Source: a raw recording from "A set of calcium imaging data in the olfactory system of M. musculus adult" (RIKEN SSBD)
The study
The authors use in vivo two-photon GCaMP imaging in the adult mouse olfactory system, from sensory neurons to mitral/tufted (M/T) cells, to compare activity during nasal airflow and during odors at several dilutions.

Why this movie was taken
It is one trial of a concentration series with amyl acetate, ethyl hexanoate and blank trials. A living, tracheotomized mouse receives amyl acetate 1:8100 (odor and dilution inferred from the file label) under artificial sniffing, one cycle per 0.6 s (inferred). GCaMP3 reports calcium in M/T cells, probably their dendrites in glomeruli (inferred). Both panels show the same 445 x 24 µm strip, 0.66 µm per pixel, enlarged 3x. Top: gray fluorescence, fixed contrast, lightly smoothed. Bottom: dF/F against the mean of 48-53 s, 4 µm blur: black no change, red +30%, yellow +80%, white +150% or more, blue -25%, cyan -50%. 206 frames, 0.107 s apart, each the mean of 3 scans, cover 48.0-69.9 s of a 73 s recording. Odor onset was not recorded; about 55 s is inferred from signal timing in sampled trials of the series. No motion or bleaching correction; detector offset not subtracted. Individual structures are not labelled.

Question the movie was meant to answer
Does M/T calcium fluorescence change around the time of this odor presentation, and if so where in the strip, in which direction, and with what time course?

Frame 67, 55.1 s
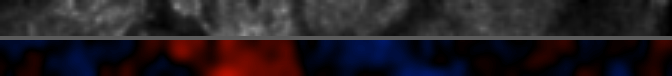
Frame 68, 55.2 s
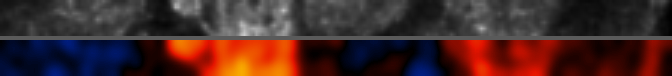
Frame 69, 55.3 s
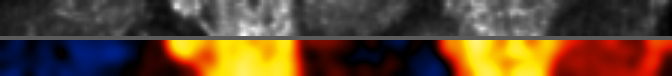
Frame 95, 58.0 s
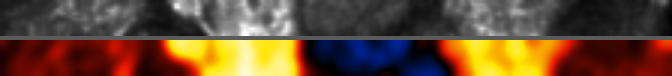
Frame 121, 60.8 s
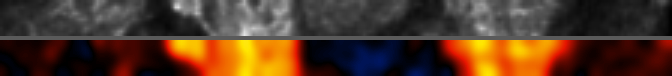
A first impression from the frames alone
Odor-linked suppression with loss of sniff ripple, then an overshoot within one sniff that lasts for seconds. Frames: this glomerulus sinks to about -10 to -15% and its 0.6 s ripple shrinks while both neighbors are excited. Near 61.9-62.0 s it flips to about +20%, then repeatedly peaks at +25-30% until about 67 s, with troughs above baseline. Earlier notes: the blank keeps its ripple near baseline, and other odor trials repeat the sequence. The suppression does not shallow as the neighbors decline, and the rebound occurs beside a still-active central glomerulus, so it does not simply copy central activity. Its timing fits the end of the right-hand pulses or of odor delivery better. Inference: lateral inhibition with rebound, odor reduction of tonic receptor drive with an off response, or delayed excitation.

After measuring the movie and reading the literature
Glomerulus silenced by odor rebounds when odor ends
While either of two fruity odors was present, one small processing unit in one mouse's smell centre dimmed and lost most of its sniff-by-sniff rhythm, and when the odor ended it came back brighter and pulsing at about its usual point in each sniff for several seconds.

The cause could not be tested: there is no sensory-axon signal, drug or stimulus record. What is seen is confirmed, in one glomerulus of one mouse: dip, ripple loss and early overshoot in 4 of 4 odor trials and in 0 of 1 blank.

Before odor, the round middle glomerulus brightens with each artificial sniff, about 6%. Airflow-locked activity without added odor is established. In amyl acetate 1:8100 the ripple falls to 1-3% and the mean to -6% while its neighbors rise by around 100% or more. Near 61.7 s it flips from -8% to +19% in about 0.3 s, then pulses between +3% and +29%. The flip is fast in 3 of 4 odor trials and gradual in ethyl hexanoate 1:300. Averaging, blur and colour decoding do not create it, since the gray panel shows the same sequence in 4 of 4 and the identically processed blank keeps its ripple. Shift, saturation and duplicate frames are also excluded.

The other trials contradict part of the first reader's account. Ethyl hexanoate 1:8100 barely excites the right glomerulus yet suppresses the middle one fully; at 1:300 the middle rebounds with the right still at 55-83%. Mean central activity fails too: at matched levels the middle is -6% in odor and +16% after. A mix of neighbors fits 63-75% of the signal, but with inconsistent signs, so pooled inhibition is neither shown nor excluded. Timing follows the inferred end of odor.

After odor, the pulses return within 14 degrees of their former phase and larger for about 3 s in 4 of 4 trials. The enlargement lasts beyond 65 s only with amyl acetate, 2 of 4. This suggests that ordinary airflow-locked drive is gated off and rebounds, which is an inference. Against a tidy story: the central glomerulus also gains a post-odor ripple in 3 of 4 trials but at a shifted phase; the blank drifts up 2-4%; and its far region brightens and left region dims at the same time, so the blank is not inert. Lateral or presynaptic inhibition, direct reduction of sensory-neuron activity, and excitation by trace odor remain open.

The nearest paper opened, on juxtaglomerular neurons, already reports odor inhibition with rebound at offset and OFF responses. Reduced glutamate accompanying M/T suppression favours lost input. What remains as new is small: the loss and larger same-phase return of the sniff ripple, in one glomerulus. The likely source paper could not be read and may plot it. I regard it as a clean, repeatable case of a known kind.

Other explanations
1) Residual-odor excitation (about 25%): suppressed at full concentration, excited by a trace after offset. For: Ehx 1:300, with more odor, rebounds later. Against: overshoot continues after right is near baseline (Aa, about 65 s) and left is below baseline (Ehx 1:8100, from 62 s), and there is no strong core excitation at onset. Lower traces are not excluded.
2) Airflow or valve step (about 5%): for, the blank drifts +2-4% after 61.7 s, and its far region brightens and left region dims at 55-61 s. Against: the blank loses no ripple (7.7 to 7.3%).
3) Scatter, motion, focus, bleaching or display (about 2%): see observation details. Spill-over from central can affect the left edge, but the overshoot is 12-14% at x 368-398 and 3% at x 428, and in Ehx 1:300 middle and central are anticorrelated (-0.60).
4) Other or mixed causes, including network or centrifugal change (about 3%). Simple copying of central is contradicted by the matched comparison.

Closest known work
Nearest: PMC3578271 (opened): mouse juxtaglomerular neurons in vivo. Odor-inhibited neurons rapidly resume firing at offset and 4/7 rebound above pre-stimulus rate; inhibition in 11% and OFF responses in 2% of 91 responding glomerular regions; isoamyl acetate is one odor shown. Same: inhibition, then rebound at offset. Differs and left as new: presumed M/T dendrites, loss of airflow-cycle ripple and its larger return near the same phase, in one glomerulus.
PMC8059884 (opened): M/T calcium suppression nearly always comes with glutamate suppression, favouring reduced input; no offset rebound in passages read.
PMC11908152 (opened): M/T glomeruli suppressed by odors including isoamyl acetate; no offset overshoot in passages read.
PMC4219419 (opened): off-responses occasional in mitral cells, none in almost 1000 tufted cell-odor pairs.
PMC8127944 (opened): cites rebound after inhibition in tufted cells.
PMC7378796 (opened): sniff-locked calcium signals.
PMC13116878 (opened): airflow-driven basal glomerular activity.
PMC7335155 (opened): antagonism in sensory neurons; cites Inagaki 2020 on widespread inhibition there.
PMC7443284: not available.

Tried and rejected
Right-hand activity as the sole driver: rejected, Ehx trials dissociate it. Mean central activity: rejected at matched levels in both Aa trials. One linear neighbour rule: coefficients inconsistent. Scatter, shift, duplicates, saturation and colour decoding: rejected as sole cause. Phase-preserving gain in central and lasting gain with Ehx: failed. Concentration dependence of dip depth: core dips are similar in all four odor trials (about -8 to -11%), possibly a floor, so untestable here.

